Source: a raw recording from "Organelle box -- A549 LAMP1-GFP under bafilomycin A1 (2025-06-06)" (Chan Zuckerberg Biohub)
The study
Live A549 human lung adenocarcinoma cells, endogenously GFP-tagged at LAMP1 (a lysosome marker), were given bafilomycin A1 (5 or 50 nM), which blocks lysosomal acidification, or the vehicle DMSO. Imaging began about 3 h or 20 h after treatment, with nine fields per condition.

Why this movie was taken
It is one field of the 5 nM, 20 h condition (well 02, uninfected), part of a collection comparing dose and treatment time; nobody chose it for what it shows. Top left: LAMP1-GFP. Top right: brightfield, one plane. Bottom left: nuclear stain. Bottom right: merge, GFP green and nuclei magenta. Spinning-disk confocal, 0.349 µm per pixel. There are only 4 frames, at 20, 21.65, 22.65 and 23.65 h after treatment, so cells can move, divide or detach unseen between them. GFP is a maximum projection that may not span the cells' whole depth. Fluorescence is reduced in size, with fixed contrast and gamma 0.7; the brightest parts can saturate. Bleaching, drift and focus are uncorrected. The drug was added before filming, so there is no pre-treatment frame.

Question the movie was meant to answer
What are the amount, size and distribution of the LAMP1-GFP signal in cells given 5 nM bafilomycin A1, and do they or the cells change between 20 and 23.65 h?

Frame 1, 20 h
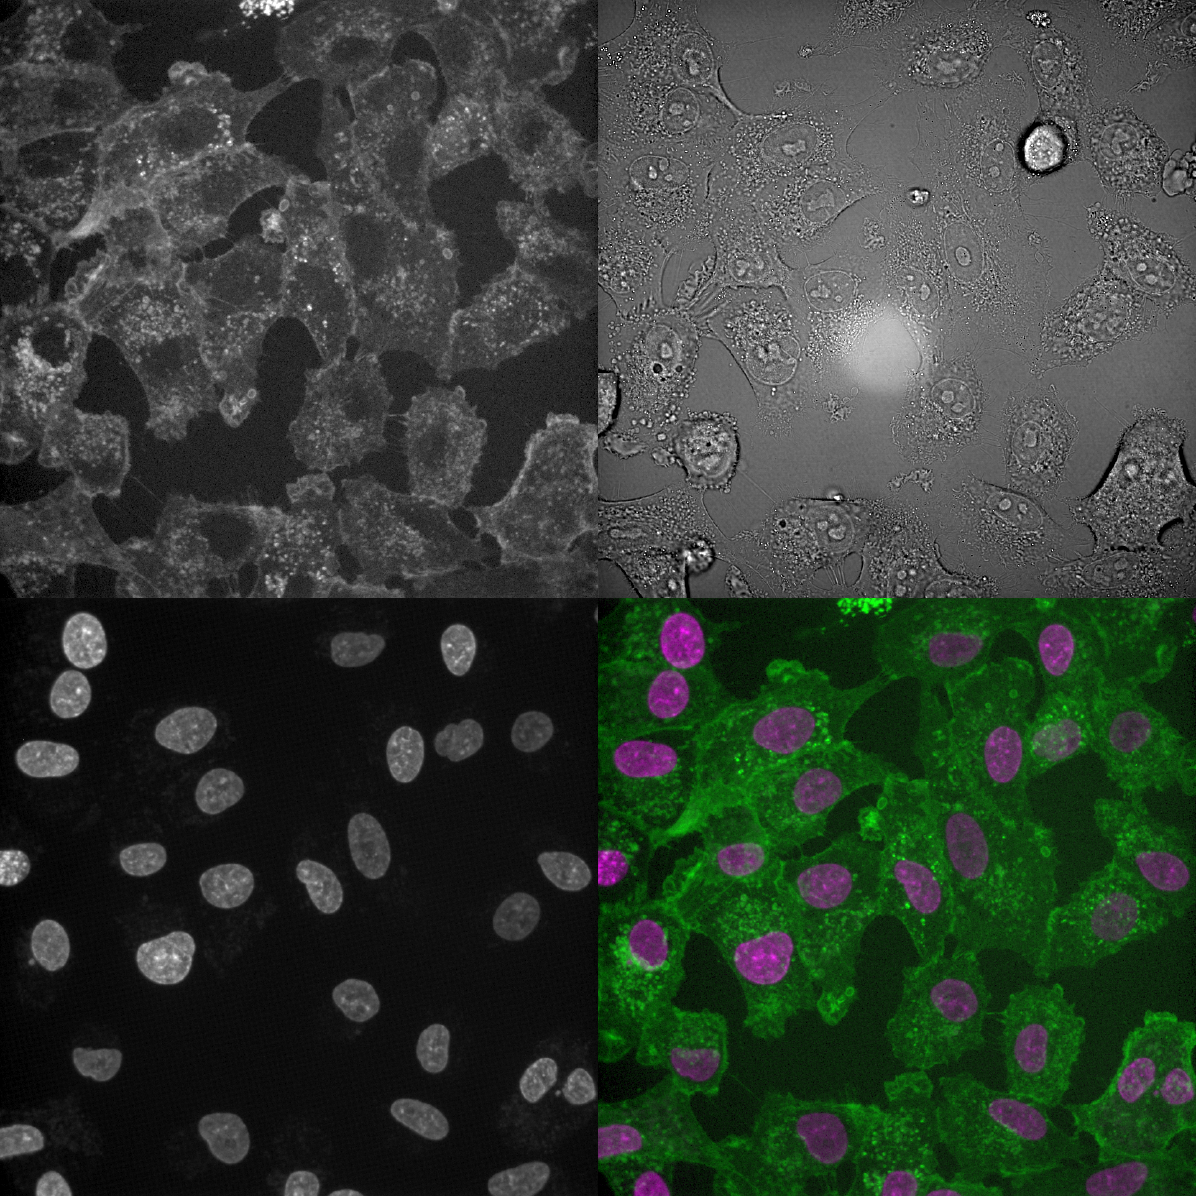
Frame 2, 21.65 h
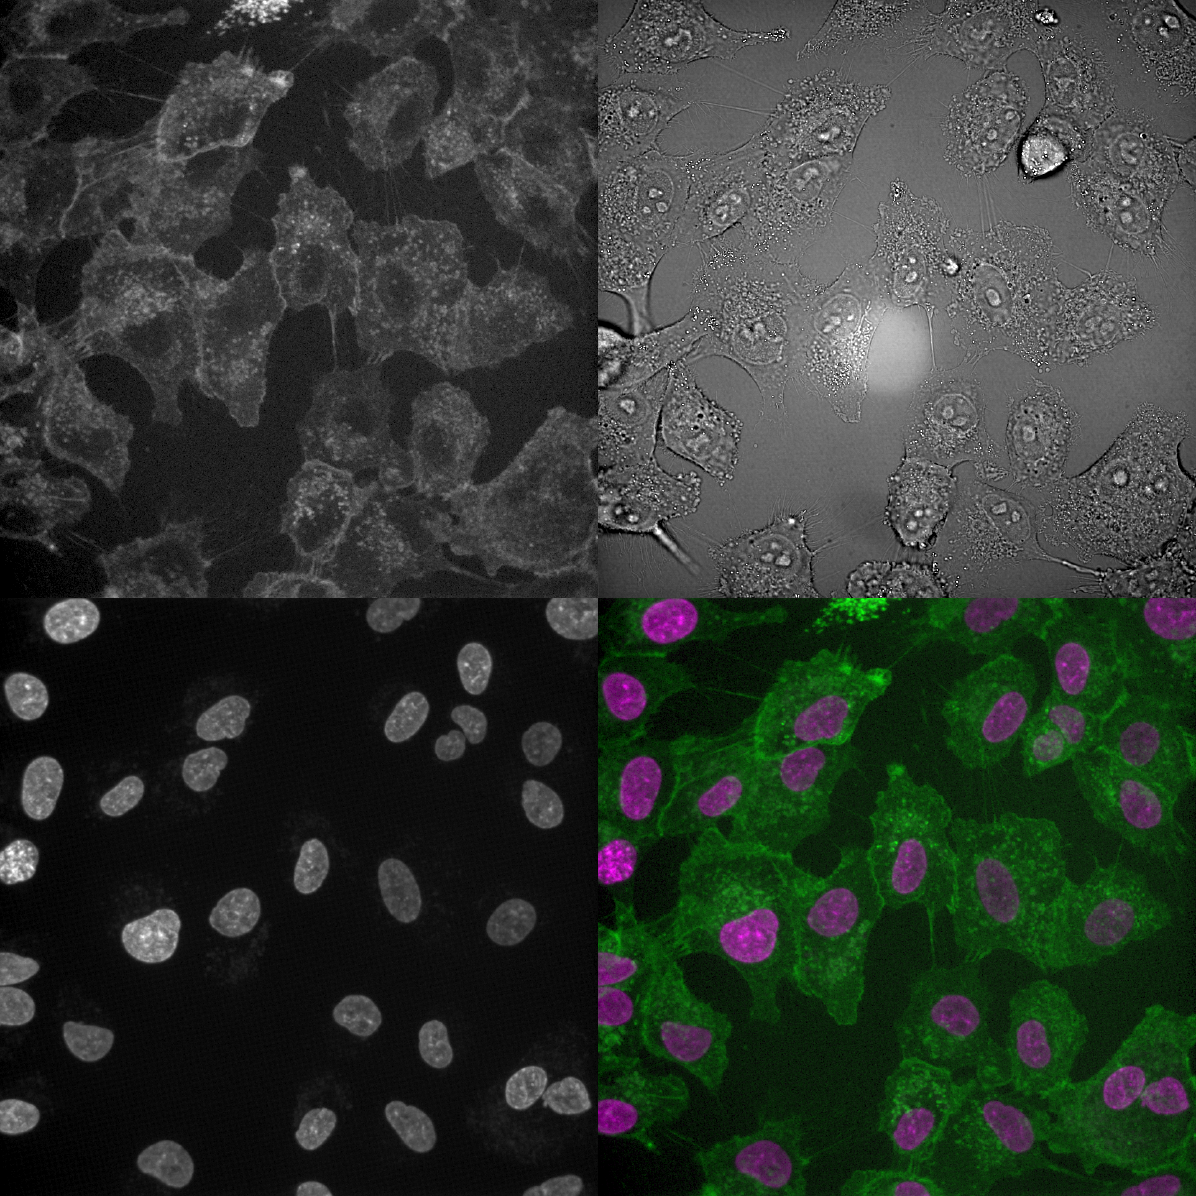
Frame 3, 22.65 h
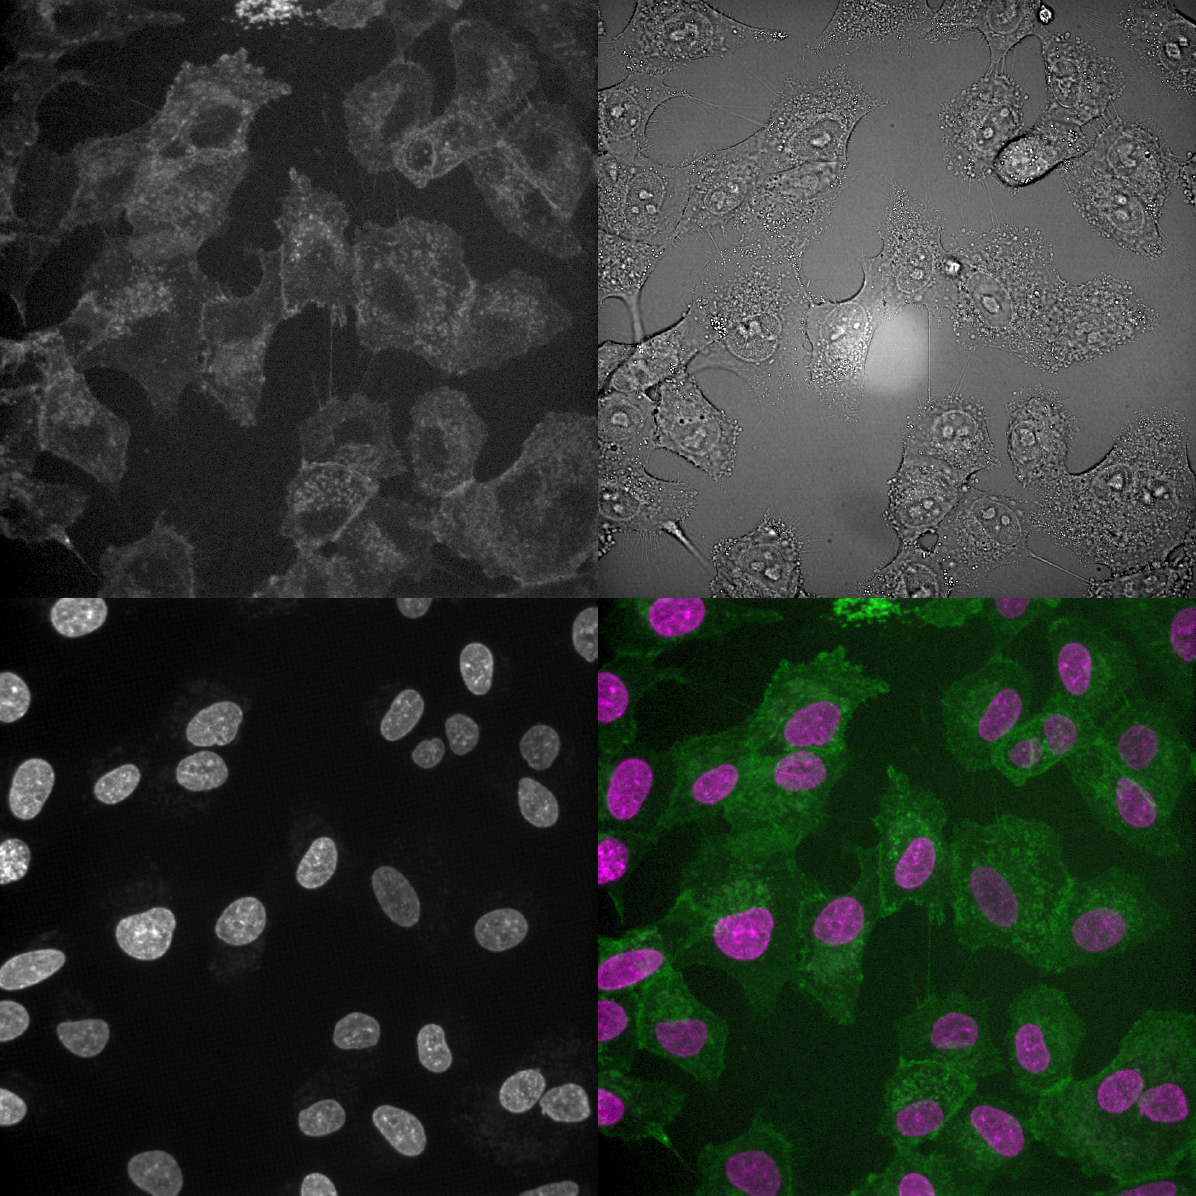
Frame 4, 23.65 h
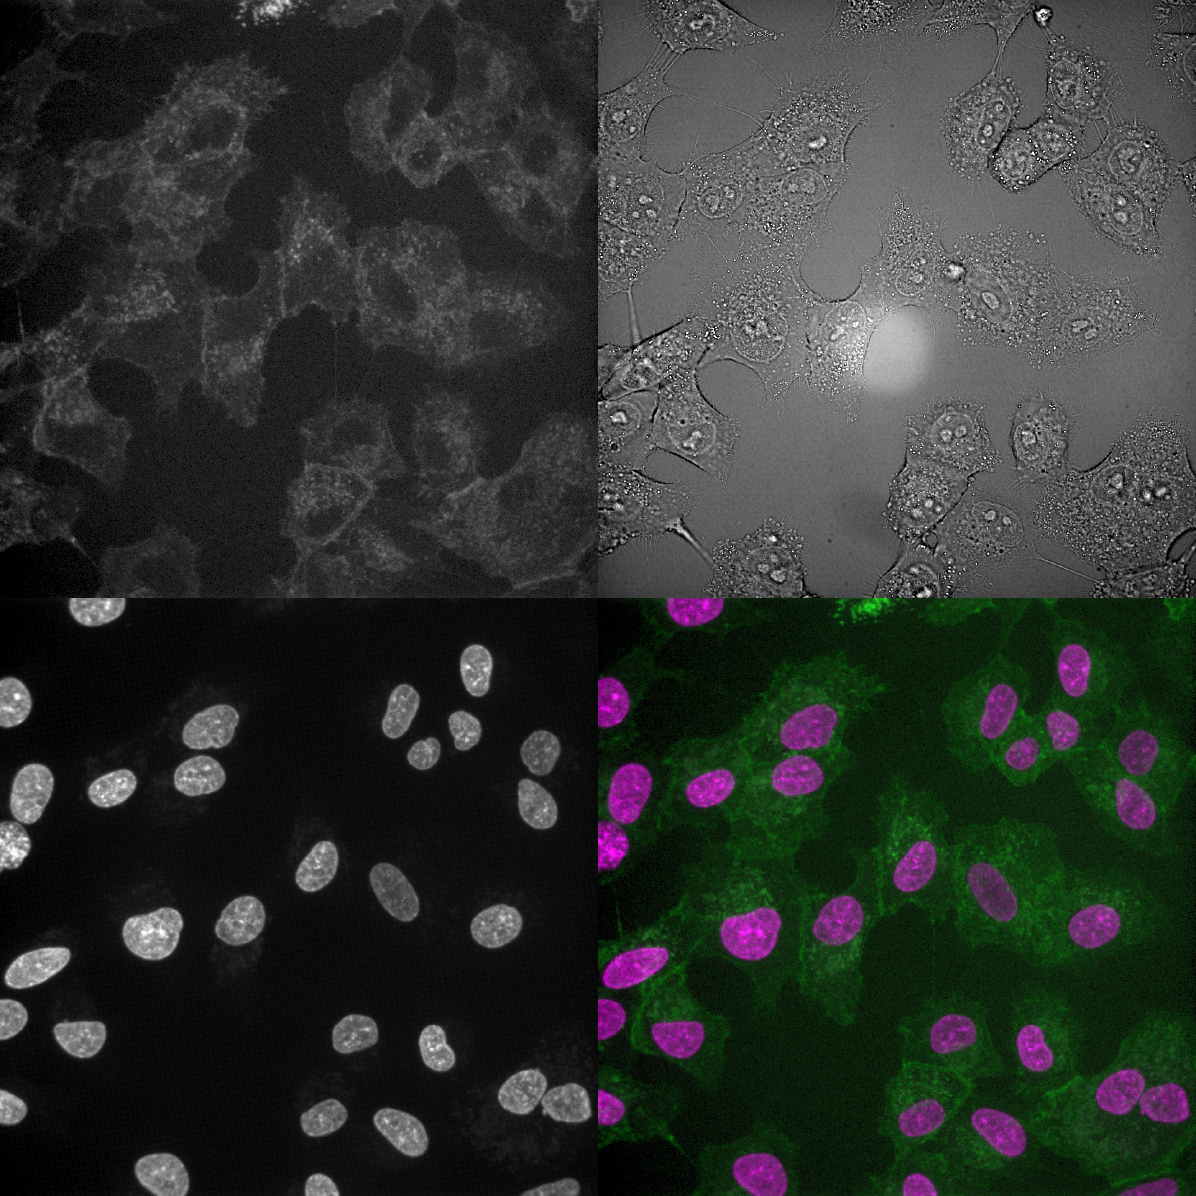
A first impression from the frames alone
LAMP1-GFP sits in haze and along cell edges rather than in compact bright lysosomes after 20 h in 5 nM bafilomycin. Frames: many weak to moderate puncta lie over strong haze, with margins and ruffles sharply outlined. The weak-puncta, edge-rich pattern lasts to 23.65 h although total signal fades. Notes: the brightest perinuclear spots are about 3.6 times the median signal here, against 6 to 8 times in vehicle. Another 5 nM field and a 50 nM field at 20 h share the pattern, but a 5 nM field at 3 h does not. Knowledge: V-ATPase block is usually expected to cause swollen, undegraded lysosomes, and some LAMP1 reaches lysosomes by way of the plasma membrane. Inference: slow V-ATPase inhibition may leave LAMP1 at the surface or in early or recycling endosomes, through failed retrieval or lysosome exocytosis, instead of enlarging lysosomes. With one vehicle field per time point, a well effect is possible, and a maximum projection could make edges and ruffles look stronger.

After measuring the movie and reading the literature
Bafilomycin dims LAMP1 spots and raises haze
In 66 of 71 cells filmed 20 hours after either dose of bafilomycin, against 2 of 53 comparison cells, a protein that normally marks bright lysosomes stood out only weakly from a raised cell-wide haze; whether that haze is the cell surface was not tested.

The deciding tests for mechanism, surface staining and endosome co-labelling, cannot be run here, and there is one well per condition. What follows is a solid observation with an open cause.

In vehicle-treated A549 cells LAMP1-GFP marks dense bright puncta beside the nucleus over a dim cell body. After 20 h in 5 nM bafilomycin the puncta are weak, the cell body glows, and contacts, ruffles and filopodia are sharply drawn. Around each nucleus I compared the brightest 1% of pixels with the median. The ratio was below 4 in 66 of 71 cells in three treated 20 h fields (22 of 22 in this movie) and in 2 of 53 cells from DMSO 20 h, DMSO 3 h and 5 nM 3 h (cut chosen afterwards). By the last frame it was below 4 in 60 of 63 treated but also 15 of 48 comparison cells, because those fade and, in the DMSO 20 h field, mostly round up and bleb. Frame 1 is the fair comparison.

Total signal is not lower. Puncta are about as numerous and no larger, but a third dimmer, while haze is about 1.5 times higher. Elongated structures gain against puncta at all 12 thresholds, though once barely in this movie, and partly because puncta dim.

Two results limit the surface interpretation. Free cell edges are no brighter relative to neighbouring haze than in controls. Signal over the nucleus, where plasma membrane should show in a projection, rises less than the perinuclear haze. So part of the haze is probably cytoplasmic membrane. Sharp filopodia and contacts still suggest that surface LAMP1 contributes. I put extra surface LAMP1 at about 45% and mostly small intracellular carriers at 30%.

A maximum projection merges surface and cytoplasm into haze and could favour ruffles in all conditions; only thicker treated cells, untested, would make it differ. Blur, focus, saturation and bleaching do not explain it. A well effect remains possible, though two treated wells agree and three comparison wells agree.

The record has no paper and says the drug enlarges lysosomes. The nearest paper opened, using 5 nM bafilomycin for 48 h in another cell line, reports expanded, brighter LAMP1 structures; concanamycin in PC-3 gave larger ones. LAMP1 returning to the surface when delivery fails is known from Arl8b loss, and alkalinisation can trigger lysosomal release within minutes. New, within ten searches, is the opposite-looking LAMP1 pattern here. Staining unpermeabilised cells in replicate wells would settle it.

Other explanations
1. Redistribution mostly into small intracellular carriers or early/recycling endosomes, little extra surface LAMP1: about 30%. For: fine cytoplasmic grain, smaller rise over the nucleus. Against: sharp contacts and filopodia.
2. More new or biosynthetic LAMP1 (expression, ER/Golgi), adding haze: about 10%. For: total slightly higher. Against: puncta themselves dim.
3. Well, density or plating effect: about 12%. For: one well per condition, one vehicle field per time. Against: two treated wells agree, three comparison wells agree.
4. Focus, display or projection: about 2%. A maximum projection could merge dorsal, ventral and cytoplasmic signal into haze and strengthen ruffles in every condition, but does not explain the difference unless treated cells are thicker, which is untested. Blur, sharpness and saturation tests fail to reproduce it.
5. Bleaching: under 1%; present at frame 1.
6. pH effect on GFP or cleaved soluble GFP: under 1% each as the main cause. A luminal tag freed from acid should brighten lysosomes; nuclei stay darker than the perinuclear haze. Tag side is not in the record.

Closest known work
Nearest: PMC11435809 (opened): TZM-bl cells, 5 nM bafilomycin for 48 h, anti-LAMP1. Same drug and dose; reports expanded lysosomes and brighter LAMP1 structures, whereas here puncta are dimmer and not larger. Cell type, time and fixed permeabilised staining differ. Left as new: the dim-puncta, raised-haze pattern of endogenously tagged LAMP1 in live A549 at 20 h.
PMC5703614 (opened): PC-3, 5 nM concanamycin; LAMP1 vesicles larger and more numerous. Also opposite.
PMC12563051 (opened): bafilomycin in HeLa and A549 slows EGFR through early endosomes, still reaching Lamp1 lysosomes. Same cell line; follows cargo, not LAMP1.
PMC13193097 (opened): Arl8b loss returns newly made LAMP1 to the surface via Rab11a. A known kind of shift; genetic cause.
PMC5893592 (opened): bafilomycin or chloroquine triggers lysosomal ATP release within 20 min; surface LAMP1 shown for poly(I:C) and ML-SA1, not bafilomycin.
PMC13327611 (opened): SARS-CoV-2 raises surface LAMP1 at unchanged total and deacidifies lysosomes; bafilomycin tested for virus egress in passages read.
PMC11864672 (opened): LAMP1 escapes turnover by CASM-induced microautophagy.

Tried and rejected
Free-edge profile as proof of selective edge enrichment: no difference. Over-nucleus signal as proof that haze is plasma membrane: it rises less than haze, so it counts partly against. Puncta loss by number: numbers are similar. First masks counted background as cell in vehicle frames, and a check masks also leak over gaps in some fields, so claims rest on perinuclear rings with local background. Blur, saturation, bleaching, nuclear sharpness: rejected. Not tested: 50 nM at 3 h (five-movie limit), more vehicle fields. All ten searches were used.

